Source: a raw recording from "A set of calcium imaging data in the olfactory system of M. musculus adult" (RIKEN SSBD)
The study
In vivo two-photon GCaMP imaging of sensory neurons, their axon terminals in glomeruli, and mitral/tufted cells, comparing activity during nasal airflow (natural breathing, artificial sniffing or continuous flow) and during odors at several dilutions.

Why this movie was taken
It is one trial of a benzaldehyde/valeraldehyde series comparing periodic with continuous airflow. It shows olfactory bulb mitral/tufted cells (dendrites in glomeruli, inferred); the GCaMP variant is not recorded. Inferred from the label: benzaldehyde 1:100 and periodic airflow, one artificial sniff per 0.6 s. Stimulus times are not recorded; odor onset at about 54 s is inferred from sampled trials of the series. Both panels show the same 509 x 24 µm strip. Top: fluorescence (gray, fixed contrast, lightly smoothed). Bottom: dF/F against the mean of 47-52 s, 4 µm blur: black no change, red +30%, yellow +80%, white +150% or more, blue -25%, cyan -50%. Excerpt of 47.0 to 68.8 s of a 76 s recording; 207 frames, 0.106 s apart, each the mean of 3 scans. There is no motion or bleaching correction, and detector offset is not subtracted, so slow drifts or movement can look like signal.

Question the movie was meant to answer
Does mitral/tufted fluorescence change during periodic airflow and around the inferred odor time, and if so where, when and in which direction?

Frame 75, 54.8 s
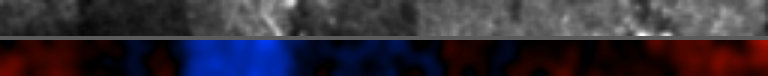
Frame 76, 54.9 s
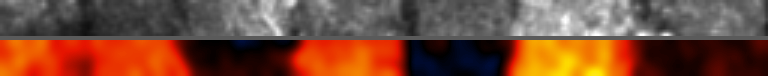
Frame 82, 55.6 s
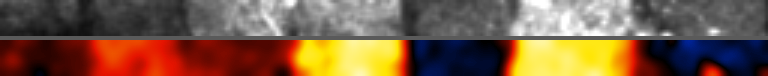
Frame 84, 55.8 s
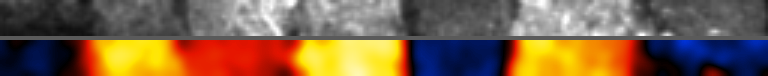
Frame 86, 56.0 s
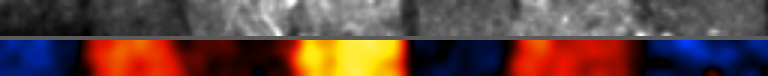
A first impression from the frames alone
Near-end glomerulus switches from brief excitation to deepening suppression that outlasts the odor. Frames: the tufts rise to about 40-50% for less than 1 s (54.8-55.7 s), cross below their mean at 55.8 s, and sink to about 25-27% below it over the next 3-5 s. The collapse of odor drive near 61 s brings no recovery step, and recovery is only slight by 68.8 s. The slow deepening is unlike the fast sniff kinetics. Notes: both continuous-airflow benzaldehyde trials also show brief excitation then later suppression, while valeraldehyde trials show little, so bleaching alone is unlikely. Inference: benzaldehyde could activate and then block or hyperpolarise the same sensory neurons, or presynaptic inhibition could build up. Lost tonic drive fits published reduced glutamate input during suppression [PMC8059884]. Detector offset is not subtracted, so the true fractional fall may be larger.

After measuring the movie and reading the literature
Brief odor burst, then lasting dimming in one glomerulus
In one cluster of mouse olfactory bulb dendrites, benzaldehyde evoked a short rise in signal and later a lasting fall in all three trials examined, and in the one trial with pulsed airflow the fall came within a second and the cluster's rhythm with the airflow almost vanished.

What could not be tested comes first: the cause. There is no sensory-terminal or glutamate signal, no blank and only one periodic benzaldehyde trial, from one glomerulus.

Mitral/tufted dendrites at the left end of the strip respond to benzaldehyde in two phases. In the main movie they rise to +39%, cross rest at about 55.7 s and fall with a time constant of 0.9 s to about -25%. Nothing recovers when other glomeruli lose their odor responses near 61 s, and the level is still -23% after 67 s. A brief peak followed by a lasting fall occurs in 3 of 3 benzaldehyde trials and a comparable fall in 0 of 2 valeraldehyde trials. However, suppression during odor occurs in only 1 of 3: in both continuous-airflow trials the patch keeps following odor pulses and drops mainly when they end. If files were recorded in number order, cumulative adaptation explains that contrast as well as airflow mode does.

In the periodic trial the patch also loses its sniff rhythm, from 4.1% to 0.3-0.5%, while another glomerulus keeps most of its own, so air was still pulsing. Rhythm falls more than brightness: to 8-9% against 28-36% here, and to 5-9% against about 75% in the far patch, which behaves similarly. Plain dimming does not predict this, though it does fit the near patch after 65.5 s. The loss is thus seen in 2 of 5 patches tested, in one trial.

Could processing have produced it? Averaging three scans leaves about six samples per sniff and treats all patches alike, so it cannot erase one patch's rhythm. The unsubtracted offset makes the size of the fall unknown; the narrow strip hides sideways and depth movement; the excerpt hides recovery. Landmarks elsewhere are stable, but texture inside the patch decorrelates to 0.63-0.76, so a small local focus change is not excluded. An argument that all trials end on one common floor was withdrawn, because the patch itself supplies most of the darkest pixels.

I infer that benzaldehyde removes this glomerulus's ongoing, partly airflow-driven activity. Sensory adaptation is slightly favoured over bulbar inhibition, but mitral/tufted calcium alone cannot decide. The nearest paper opened, PMC8059884, reports biphasic and suppressed glutamate input and weaker inhalation coupling at high concentration. What is left as new is the pairing of brief excitation with a lasting loss of level and rhythm; the likely source paper could not be read and may plot it.

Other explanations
1. Inhibition within the bulb (presynaptic GABA-B/D2, feedforward or lateral): about 35%, untested. For: neighbours fire while this patch is suppressed; far patch also falls; tau 0.6-0.9 s. Against as sole cause: outlasts neighbours' odor responses by nearly 8 s with slight recovery, and valeraldehyde drives two neighbours above 100% with no comparable lasting fall. Published dual imaging found suppressed calcium nearly always with suppressed glutamate, which presynaptic inhibition would also give.
2. Intrinsic after-hyperpolarisation or undershoot after firing: about 12%. For: other patches undershoot after odor (p6 -12.5%, p3 -16.5%), and p3 does so with valeraldehyde too, so undershoot itself is not benzaldehyde-specific. Against: the patch fires under 1 s in movie 43 and is suppressed longest there.
3. Local focus shift or haemodynamic absorption: about 10%. For: texture decorrelation and failed border registration; similar texture loss in movies 41, 42; vessels not measured. Against: stable landmarks elsewhere, rhythm loss exceeding dimming, no comparable lasting fall with valeraldehyde.
4. Bleaching or slow drift: under 2% (flat baseline, odor-locked fall).
5. Trial order: if file numbers follow recording order, odor-period means run -2.4, -5.2, -23.5% over movies 41, 42, 43; cumulative adaptation may explain the difference attributed to airflow mode. Cannot be separated.

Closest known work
Nearest: PMC8059884 (opened, passages): glutamate and calcium imaging on mitral/tufted dendrites; biphasic (excited and suppressed) glutamate responses in 26 of 748 glomerulus-odor pairs, pure suppression in 54 of 748; more adaptation and less inhalation coupling at higher concentration. Same: response class and loss of inhalation coupling. Left as new: the pairing, in one glomerulus, of brief excitation with a seconds-long loss of both level and airflow rhythm that outlasts the odor; I did not find it in the passages read.
PMC13116878 (opened, passages): stable glomerulus-specific basal activity driven partly by spontaneous and airflow-evoked sensory firing; passages read do not report odor-evoked silencing.
PMC4585128 (opened, passages): 30-s odor depresses later responses for minutes, attributed to peripheral adaptation; differs, since it is not a below-baseline signal.
PMC11908152 (opened, passages): concentration-dependent excitation and suppression in mitral/tufted glomeruli, benzaldehyde included; not this time course.
PMC7335155 (opened, passages): mixture antagonism in sensory neurons; not silencing of airflow drive.
PMC5890244 (opened, passages): M72 cells, benzaldehyde a ligand; first sniff only.
PMC4219419 (opened, no matching passages).

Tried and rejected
Bleaching (flat baseline). Strip-wide lateral motion (at most 0.5 um, control shift recovered). Repeated frames (none). Black clipping (about 0.2% of near-patch pixels over the movie). Spill-over as source of pulses in continuous trials (pulses peak near column 6, away from the border, and the same neighbour pulses in movie 43 without producing them). Loss of airflow (p3 keeps rhythm). Simple dimming as cause of rhythm loss during and just after odor, though it fits after 65.5 s. My own common-floor argument, withdrawn as nearly circular. The claim that continuous trials share the main movie's time course. Not excluded: local focus change. A first registration script failed and was redone. A second periodic benzaldehyde file was unavailable.

